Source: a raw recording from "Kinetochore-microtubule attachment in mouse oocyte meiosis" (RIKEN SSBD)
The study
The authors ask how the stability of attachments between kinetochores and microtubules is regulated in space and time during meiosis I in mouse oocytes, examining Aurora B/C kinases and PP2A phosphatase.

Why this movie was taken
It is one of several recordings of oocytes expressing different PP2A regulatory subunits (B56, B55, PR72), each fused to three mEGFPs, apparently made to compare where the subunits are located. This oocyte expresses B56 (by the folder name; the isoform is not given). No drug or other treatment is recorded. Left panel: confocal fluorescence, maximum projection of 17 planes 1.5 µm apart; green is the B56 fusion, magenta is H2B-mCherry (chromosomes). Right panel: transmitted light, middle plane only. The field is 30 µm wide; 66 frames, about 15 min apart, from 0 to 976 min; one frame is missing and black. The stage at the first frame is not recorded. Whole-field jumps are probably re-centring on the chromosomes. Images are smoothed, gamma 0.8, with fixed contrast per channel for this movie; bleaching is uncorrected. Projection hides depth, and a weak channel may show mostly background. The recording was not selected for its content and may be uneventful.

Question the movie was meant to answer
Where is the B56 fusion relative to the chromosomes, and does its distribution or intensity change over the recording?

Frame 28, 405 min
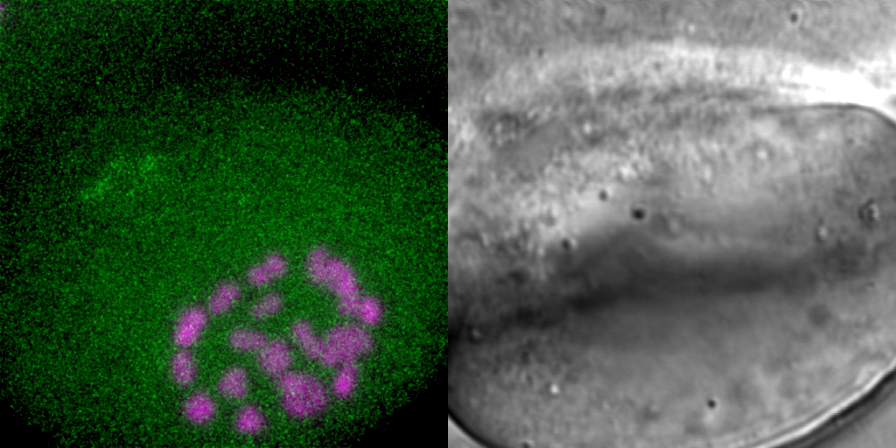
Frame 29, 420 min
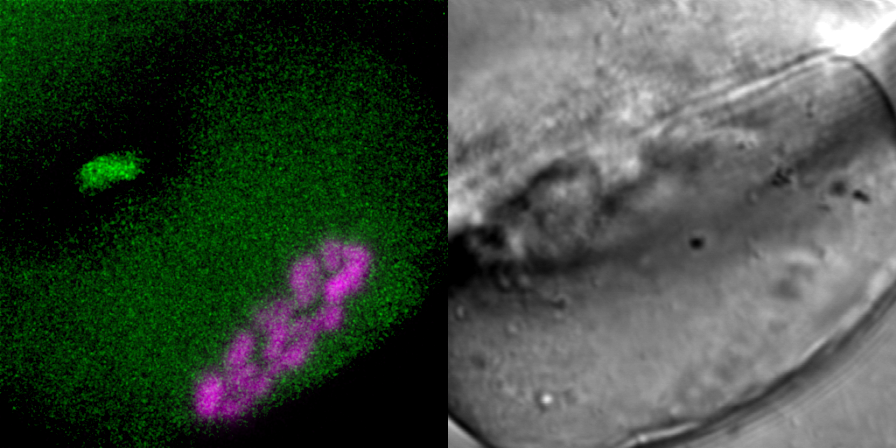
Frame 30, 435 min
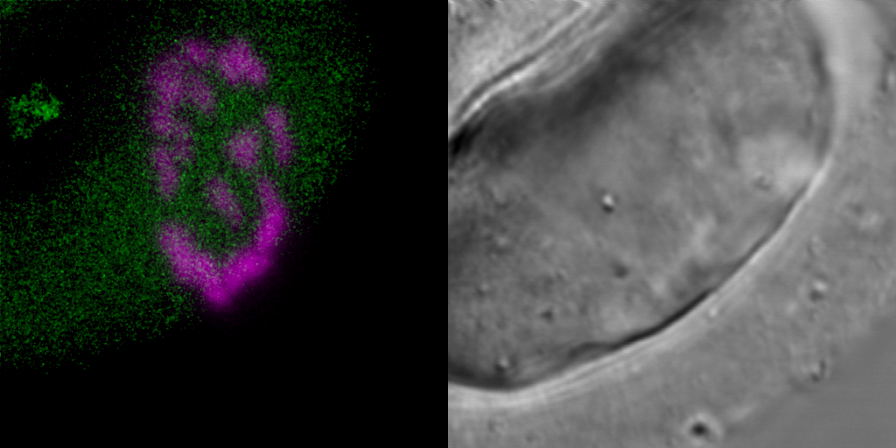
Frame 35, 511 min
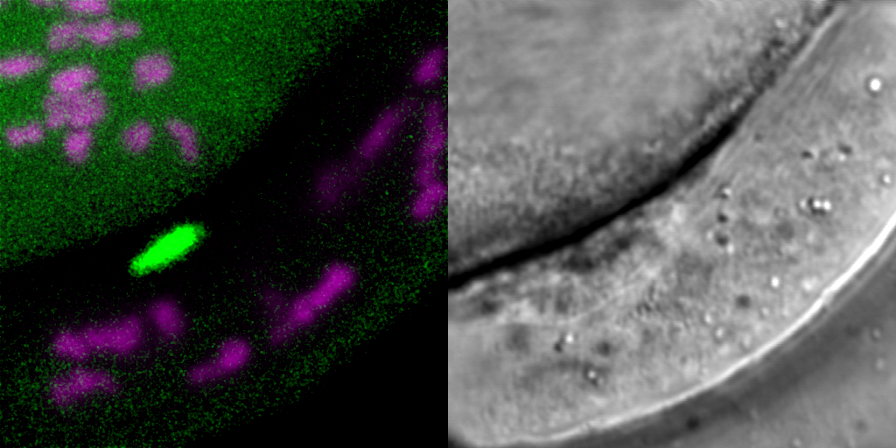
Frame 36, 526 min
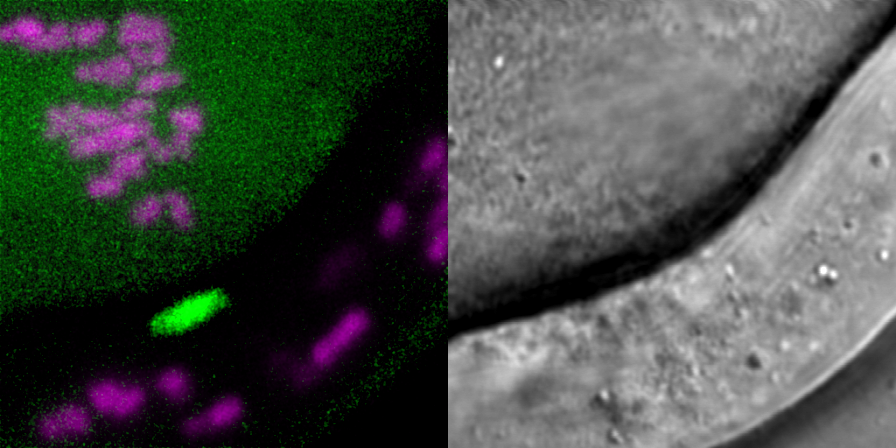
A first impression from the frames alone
B56 concentrates on the central spindle within one interval and stays on the midbody for over two hours. Seen: no distinct streaks lie between the sets at 390 min; streaks appear at 405 min, a compact body at 420 min, and an intense lens about 6 by 2 µm along the cleft at 496-526 min, still visible at 556 min. At 496-526 min it lies in a dark cleft with little B56 on either side, so cytoplasmic overlap cannot explain it. It is the fusion's only unmistakable specific structure here, in an oocyte with no kinetochore foci. Established: PP2A-B56 binds LxxIxE-type motifs, and published work describes the mouse oocyte midbody as an unusual, translationally active structure with a cap. Inference: B56 may dock on central-spindle or midbody proteins, or fusion protein may be made or trapped there. Specificity is supported by brightness or streaks in other B56 oocytes and absence in one B55 oocyte, where the midbody could have been missed.

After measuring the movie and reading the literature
B56 phosphatase subunit marks egg's division bridge
In all three mouse egg cells examined that carried a fluorescent version of the phosphatase subunit B56, it gathered where the egg pinches off its first polar body and stayed visible there for about two hours or more, as work in other dividing cells would lead one to expect.

No tag-only oocyte, endogenous staining or midbody marker exists in this dataset, so what is shown here is where a B56 fusion goes, not why.

When a mouse oocyte completes meiosis I, the microtubules between the separating chromosomes are squeezed into a midbody linking egg and first polar body. In this oocyte the B56 fusion marks that place strongly. Nothing distinct lies between the chromosome sets at 390 min. At 405 min two faint streaks appear, barely above noise in the measurement; from 420 to 556 min a compact body sits in the cleft in 10 of 10 frames. At its clearest it is about 4-5 by 1.6 um and at least 4-5 times the field's cytoplasmic level, a lower bound because many pixels are saturated. Projection cannot create such a body in an almost black cleft, though it hides depth. Brightening should not be read as kinetics, since focus and field jump, and disappearance may be loss from the imaged volume.

The body appears in 3 of 3 B56 oocytes viewed. L23 shows a fibrous streak at frame 27 and a body until frame 35; L20 shows streaks at frame 29 and a dimmer, intermittent body to about frame 45, often no brighter than cytoplasm. L23 also has clear kinetochore foci, so the midbody is not the fusion's only specific site in the dataset, though it is in L18.

Specificity is unproven. Two of two B55 oocytes show no such body by eye, but their midbodies are unmarked, and simulated bodies at one to two times cytoplasm were missed in some frames. Some B55 detector peaks reach high z in dark fields. The one PR72 oocyte has a single weak spot near the cleft.

The simplest reading is recruitment by central-spindle partners. In somatic cells, PP2A-B' binds the midbody protein Cyk4/RACGAP1 (PMC5586252, a check, the nearest paper opened), and KIF4A works with PP2A-B56 at the anaphase central spindle (Bastos 2014, not openable; discussed in PMC7108865). The oocyte midbody contains centralspindlin and its arms persist into metaphase II (PMC10654508), so a two-hour signal is unsurprising. Trapping or local translation of overexpressed protein is the main rival.

The source paper was not readable; its abstract is silent on the midbody, though Figure S3A presumably shows B56 localisation. I found no report of B56 at the oocyte midbody in the searches made, which cover only open papers. What is left as new is the live meiotic localisation in three oocytes: real, repeated, and of modest interest.

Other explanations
1. Non-specific trapping, aggregation, or local translation at a dense midbody, about 20%. For: the mouse meiotic midbody is translationally competent, and one weak spot is near the cleft in the PR72 oocyte at frame 42 (d=62, z=12, 1.1 times field green). Against: it begins as spindle-like streaks in 3 of 3 B56 oocytes, and 0 of 2 B55 oocytes with the same tag show a body, within the sensitivity limits above. 3mEGFP alone is not in the dataset.

2. Display, projection or overlap artefact, below 3%. Against: the body stands in a nearly black cleft in 10 consecutive frames and repeats in two other oocytes.

3. All subunits go there, but the B55 midbodies were out of focus, out of field or too dim. About 35% for this sub-claim; it does not affect B56 localisation.

4. Autofluorescent debris or surface material, below 3%: timing and streaked onset in three oocytes argue against it.

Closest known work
Nearest paper opened: PMC5586252 (passages read). Midbody proteins carry B'(B56)-binding motifs; PP2A-B' binds Cyk4/RACGAP1, a midbody centralspindlin component, and acts in cytokinesis. Same phosphatase family and structure; somatic cells. Left as new: the fusion seen live at the mouse oocyte meiosis I cleft in 3 of 3 oocytes, for about 2 h or more.

Bastos, Cundell and Barr 2014, JCB (PMC4274259): not in the open collection; known from its title and citing papers. KIF4A and PP2A-B56 oppose Aurora B at the anaphase central spindle.

PMC7108865 (passages read): KIF4A binds B56 through an LxxIxE motif plus a basic patch.

PMC10654508 (passages read): mouse oocyte midbody and cap with MKLP1 and RACGAP1, translationally competent, arms persisting to metaphase II. Same structure; no PP2A-B56 in the passages found.

PMC5268449 (passages read): Kif4 in mouse oocytes, discusses PP2A binding; no oocyte B56 midbody in the passages found.

PMC7072534 (searched within): review of PP2A-B56 in oocyte meiosis; no midbody or central-spindle localisation in the hits.

PMC6398977 (searched within): B56 isoforms at centromere and kinetochore; hits were reference-list entries only.

PMC10979585 and PMC5171826 (search abstracts only): KIFC3 and Kif2a move to the oocyte midbody at telophase I.

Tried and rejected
Measurements that went against the reading:
- L18 frame 28 is only z=7.4, against noise up to 6.5.
- L20: body/cytoplasm ratio is 0.5-1.0 at frames 40, 44 and 45 and 1.4-3.0 elsewhere in the frames measured; no clear body by the detector at frames 30-32 and 43. L23 frame 30 gives 1.35 with the body at the image edge; frames 36-38 show none.
- B55 detector peaks are not all low: L4 frame 37 gives z=13.9 and a ratio of 2.1; L1 frames 31-37 give z 13-30. By eye these are grainy or broad cytoplasm in dark fields, not a compact body, so z alone does not separate the groups.
- Simulated bodies were missed in L4 at lower contrast. They were placed on a fixed grid in five frames, not only in the cleft.
- PR72 frame 42 spot: claim of absence rejected.

Rejected readings: recruitment kinetics from brightness (saturation, focus dips, field jumps); B56-versus-B55 specificity as shown. L20 frames 46-47 are edge peaks. L13 (B56) and L9 (B55) were not opened; all five openings were used.

